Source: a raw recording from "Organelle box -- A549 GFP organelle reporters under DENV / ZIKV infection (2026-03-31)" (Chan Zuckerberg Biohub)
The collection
Live A549 human lung adenocarcinoma cells, each well carrying one GFP-tagged organelle marker (SEC61B, TOMM20, EEA1, PEX3, CLTA or RAB11A), were imaged every 6 h with dengue virus, with Zika virus, or uninfected (two control wells). For SEC61B there are 9 dengue fields (well C1), 9 Zika fields (D1) and 18 control fields (A1, B1). Nobody chose this field for what it shows, and it may be uneventful.
This movie: one field of dengue well C1. Left, GFP-SEC61B, marking the endoplasmic reticulum, as a maximum projection that may not span the cells' whole depth; right, label-free phase of the same field, one plane. There are four frames, at 0, 6, 12 and 18 h after the first; filming began a few hours after virus was added, and the dose is not given. Scale 0.352 µm per pixel. Contrast is fixed, with gamma 0.7; the brightest parts can saturate. Bleaching, drift and focus are uncorrected. No channel reports which cells are infected, and cells can move, divide or detach unseen between frames. Fields of one well may overlap and are not independent replicates.

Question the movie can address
Do the distribution and brightness of the ER reporter, and the shape and number of cells, change over 18 h in a dengue-exposed well, and how does this compare with the uninfected and Zika wells?

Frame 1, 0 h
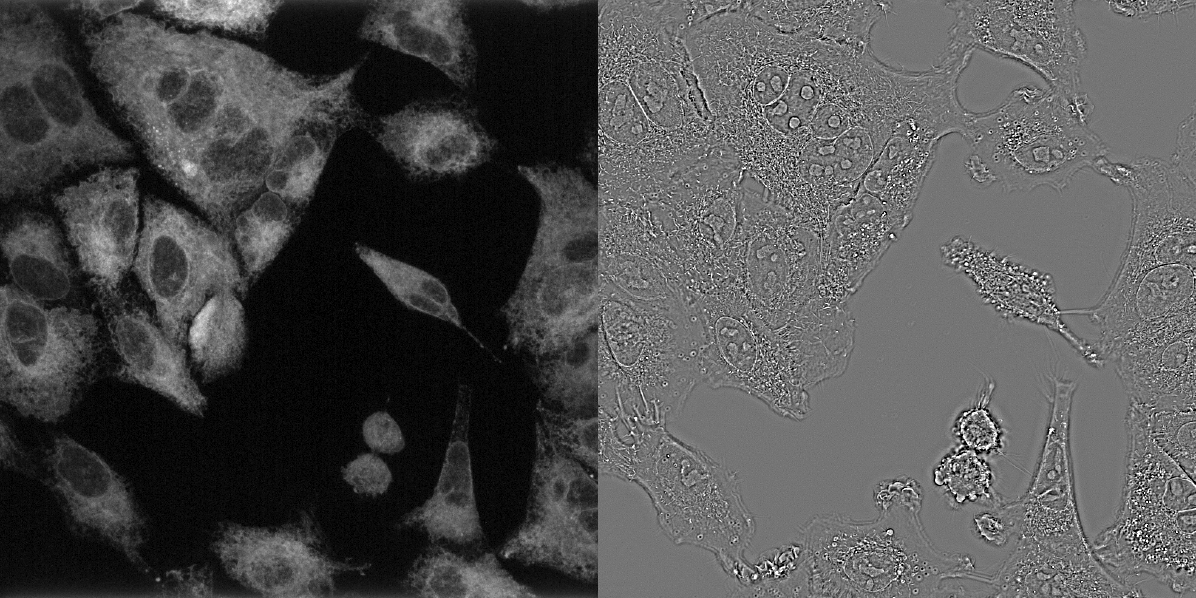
The endoplasmic reticulum (ER) of these A549 cells is a continuous network of sheets and tubules joined to the nuclear envelope. SEC61B belongs to the Sec61 channel, which threads new secretory and membrane proteins into the ER, so its GFP tag outlines this organelle. Dengue depends on the same machinery: other work shows that its polyprotein is made and inserted at the ER, its RNA replicates in pockets of remodelled ER membrane, and new particles bud into the lumen. The experiment asks whether exposure visibly reorganises the ER or costs cells over 18 h.

Most cells now look spread and attached, with reporter dense around the nucleus, thinning to a lacy periphery, rimming many nuclei and excluded from their interiors. Some cells, such as two beside the giant, already have a mildly denser ER patch next to an indented or lobed nucleus; uninfected fields contain such cells too, so neither feature signals infection. A compact, intense ER mass at the cluster's edge shows no nucleus and lies over a flat lamella in phase, so it may be ER-rich cytoplasm of an overlapping cell. One very large cell holds several nuclei, which A549 cultures can contain without infection. Two small, rounded neighbours with rough surfaces and no clear nuclear shadow could be newly divided daughters or detaching, dying cells. The slender cell in the gap may be migrating or retracting. This is an early post-exposure baseline, not a pre-virus state.

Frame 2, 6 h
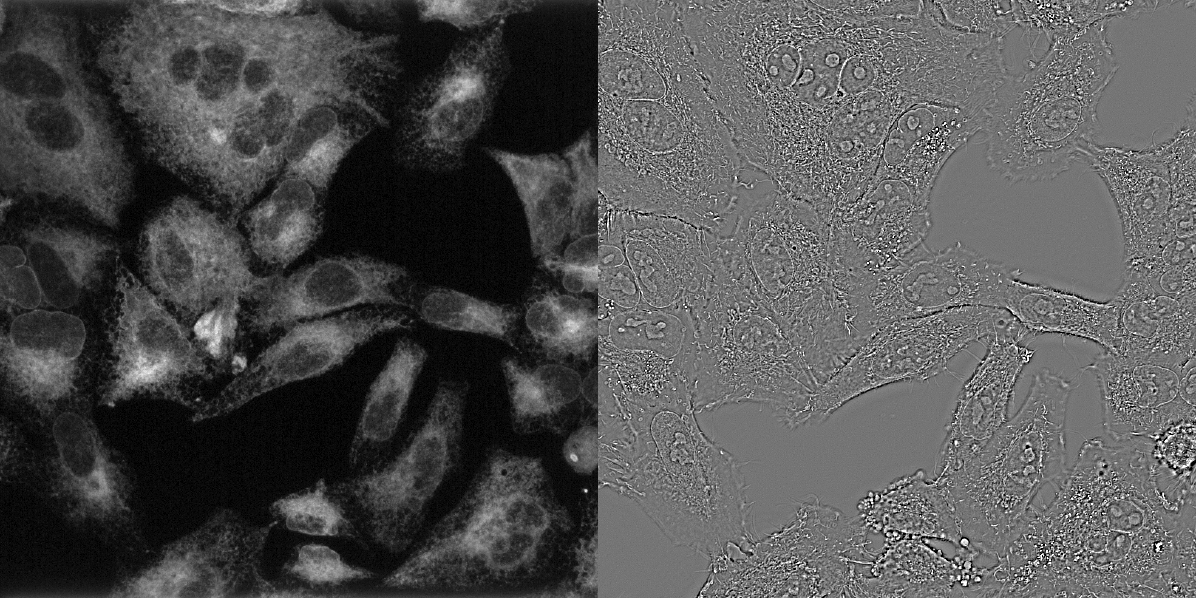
The A549 cells have spread and moved into the gap, where several elongated, attached cells now form a thin bridge between the two clusters. Cell-free area in view falls from about a third to under a fifth, and the bridging cells keep smooth nuclear outlines and lacy peripheral ER, so there is no sign here of widespread cell loss. The two rounded neighbours are gone from their place. Two small, rough-surfaced cells with visible nuclei now sit side by side about 35 µm away, so the pair may have been daughters that respread and moved, but 6 h is too long to trace them or exclude detachment.

In several cells the SEC61B reporter is now a little more concentrated beside the nucleus. Compact bright spots rise from one to eight, against no more than three in each of three uninfected fields at this time, but the brightest reporter is no brighter than before. This is at most a slight early shift; dengue can remodel perinuclear ER, but polarised or thicker cytoplasm would look similar. The multinucleate giant persists with little obvious ER change. The intense ER mass at the cluster's edge has shrunk to bright clumps, but no nucleus or dying cell body is visible there, so it has probably contracted as a cytoplasmic fragment or protrusion. At the far edge of the gap, a newly rounded cell with a bright ring-shaped inclusion could be dying or dividing; an uninfected field also has a round cell with one bright inclusion at this time.

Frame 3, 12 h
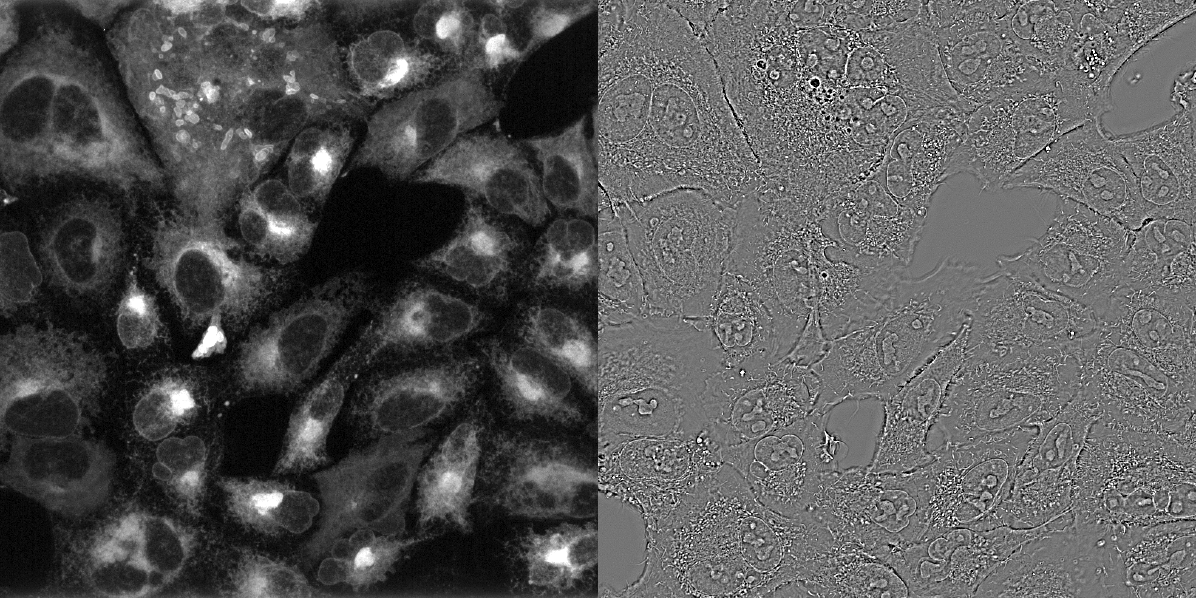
The ER of many cells has now been gathered into a compact mass beside the nucleus, a much stronger polarisation than at 6 h. SEC61B there is intense, partly saturated, while lacy ER persists at the periphery. Strongly concentrated reporter occupies about 2.5% of the cell area, up from 0.3%; three uninfected fields never exceed 0.2%, even when crowded, whereas another dengue field reaches 2.8% and a Zika field 1.2%. Crowding or reporter overexpression alone therefore explains it poorly, and virus exposure is the likely cause, although no cell is shown to be infected. In other cells dengue and Zika condense ER into a perinuclear replication compartment (PMC10754076). One mass rings a dark hollow beside the nucleus, as in the doughnut-shaped compartments built around the centrosome (PMC8699624). Several adjacent nuclei are indented or lobed, but uninfected cells without masses also have lobed nuclei, so the mass need not have shaped them.

The multinucleate giant has lost its reticular ER: bright rings and curls lie in a diffuse haze. Its ER has probably vesiculated or formed whorls, which strong ER stress can induce and which carry Sec61 (PMC8026990). Separate round, dark bodies in phase may be vacuoles or lipid droplets. At least three smaller cells are hazy too, one keeping a bright spot beside its nucleus. Meanwhile cells have largely filled the gap, so there is no net loss. The bright clump hangs on a thin stalk, with only a small flared process and no cell body in phase, consistent with a protrusion or cytoplasmic remnant.

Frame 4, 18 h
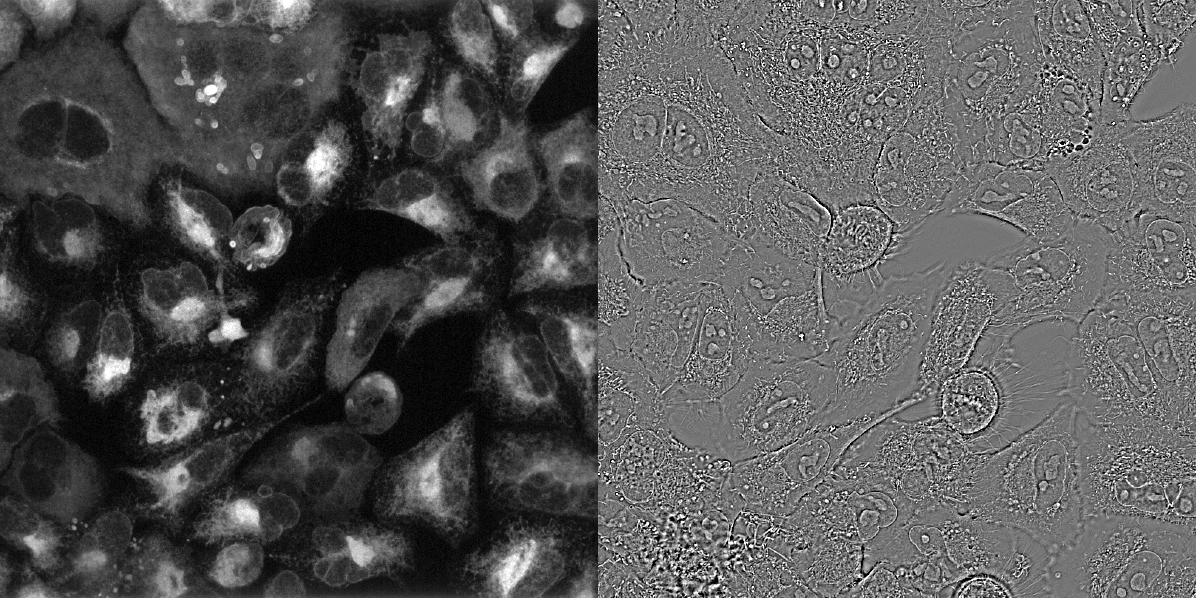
The perinuclear ER masses persist, and strongly concentrated reporter still occupies about 2.4% of the cell area, but several masses are broader and less saturated. Their ER may have loosened; a focus change could contribute, while bleaching is less likely because ordinary reporter brightness holds steady in the control fields. A second dengue field keeps its masses equally saturated, so loosening is not general. SEC61B encircles a hollow beside the nucleus in one cell; in another, the apparent hollow contains a nucleolus-like body, so the ER there probably wraps a lobe of the nucleus itself. Lobed nuclei remain common, as they are in uninfected fields.

The giant cell's rings and curls have dwindled to a few bright bodies within the haze. It is still attached and its nuclei and nucleoli look intact, so ER collapse has not yet killed it. Its binucleate neighbour and an elongated cell beside the gap are similarly hazy, through either dispersed reporter or finely fragmented ER; their nuclei still exclude it.

Two cells in the interior have rounded up, and a third shows at the field's edge. Both interior cells have retraction fibres and smooth outlines, so they recently withdrew from a spread shape. One has a band across its middle that could be aligned chromosomes; the other carries folded, bright ER. Uninfected cells also round with ER pushed outward, so mitosis is at least as likely as injury. A coarse, granular heap has appeared over cells at one corner and is probably the remains of a dead cell. Most cells remain attached, so widespread killing is not evident.

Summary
The ER of A549 cells is a continuous membrane system where Sec61 threads new proteins into the membrane or lumen. Other work shows that dengue makes its polyprotein, replicates its RNA and assembles particles on this membrane. At 0 h most cells held a spread ER, dense around the nucleus and lacy at the edge. By 6 h elongated cells bridged the gap and a few cells had a slightly brighter patch beside the nucleus. By 12 h many cells had gathered SEC61B into an intense mass beside the nucleus, while some peripheral ER remained. At 18 h the masses persisted, though several were broader and less saturated. The multinucleate giant took another course: its network gave way to rings and curls in a haze at 12 h and to a few bright bodies at 18 h, and several smaller cells also became hazy. At 18 h a few cells were rounded, possibly dividing, and one granular heap was probably a dead cell, but most cells stayed attached. Uninfected fields lacked the masses, so virus exposure is their likely cause, but no cell is identified as infected.

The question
ER distribution clearly changes, mainly between 6 and 12 h. Strongly concentrated reporter covers almost none of the cell area at 0 h, 0.3% at 6 h, 2.5% at 12 h and 2.4% at 18 h. Three uninfected fields from two wells never exceed 0.2%. A second dengue field follows the same course, reaching 3.2%. A Zika field also forms masses, but smaller, rounder and over less area (1.7% at 18 h), with more hazy cells and bright vesicle-like bodies. Typical reporter brightness within cells falls by about a fifth in the exposed fields while masses brighten, but changes by less than a tenth from 0 to 18 h in controls. This fits redistribution, though saturation, focus and cell spreading prevent a reliable total. Cells crowded and the gap shrank here as in controls, so dengue caused no net loss in view; division, migration and drift cannot be separated at 6 h intervals. Each virus occupies one well, so a well effect cannot be excluded.

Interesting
1. Some masses form rings around a hollow beside the nucleus, resembling the doughnut-shaped compartments reported for Zika and dengue serotype 2. There, mature dengue forms were seen only at 48 h, in another cell line (PMC8699624), so these masses appear early. The shape is clear in single cells, its identity likely but unproven. Lobed nuclei are weak evidence because controls have them too. Stain NS3 or double-stranded RNA with a centrosome marker, and measure nuclear shape blind in all wells.

2. Cells show two ER states, a perinuclear mass with peripheral network or a haze without resolvable network, and one hazy cell at 12 h keeps a bright perinuclear spot. Haze may be a later stage, a separate stress, fragmented ER or released reporter. Moderately sure that the states differ. Image every 10–20 min with a second ER membrane marker, then stain for virus.

3. The giant cell stayed attached as its ER changed into rings, curls and then bright bodies. ER whorls are one possibility, since ER stress makes them and Sec61 enters them (PMC8026990). Clearance by ER-phagy is less obvious in an infected cell, because the dengue protease cleaves the ER-phagy receptor FAM134B (PMC7670425). The change is clear, the mechanism a guess. Correlative electron microscopy and LC3 or LAMP1 imaging, with and without lysosomal inhibition, would test it.

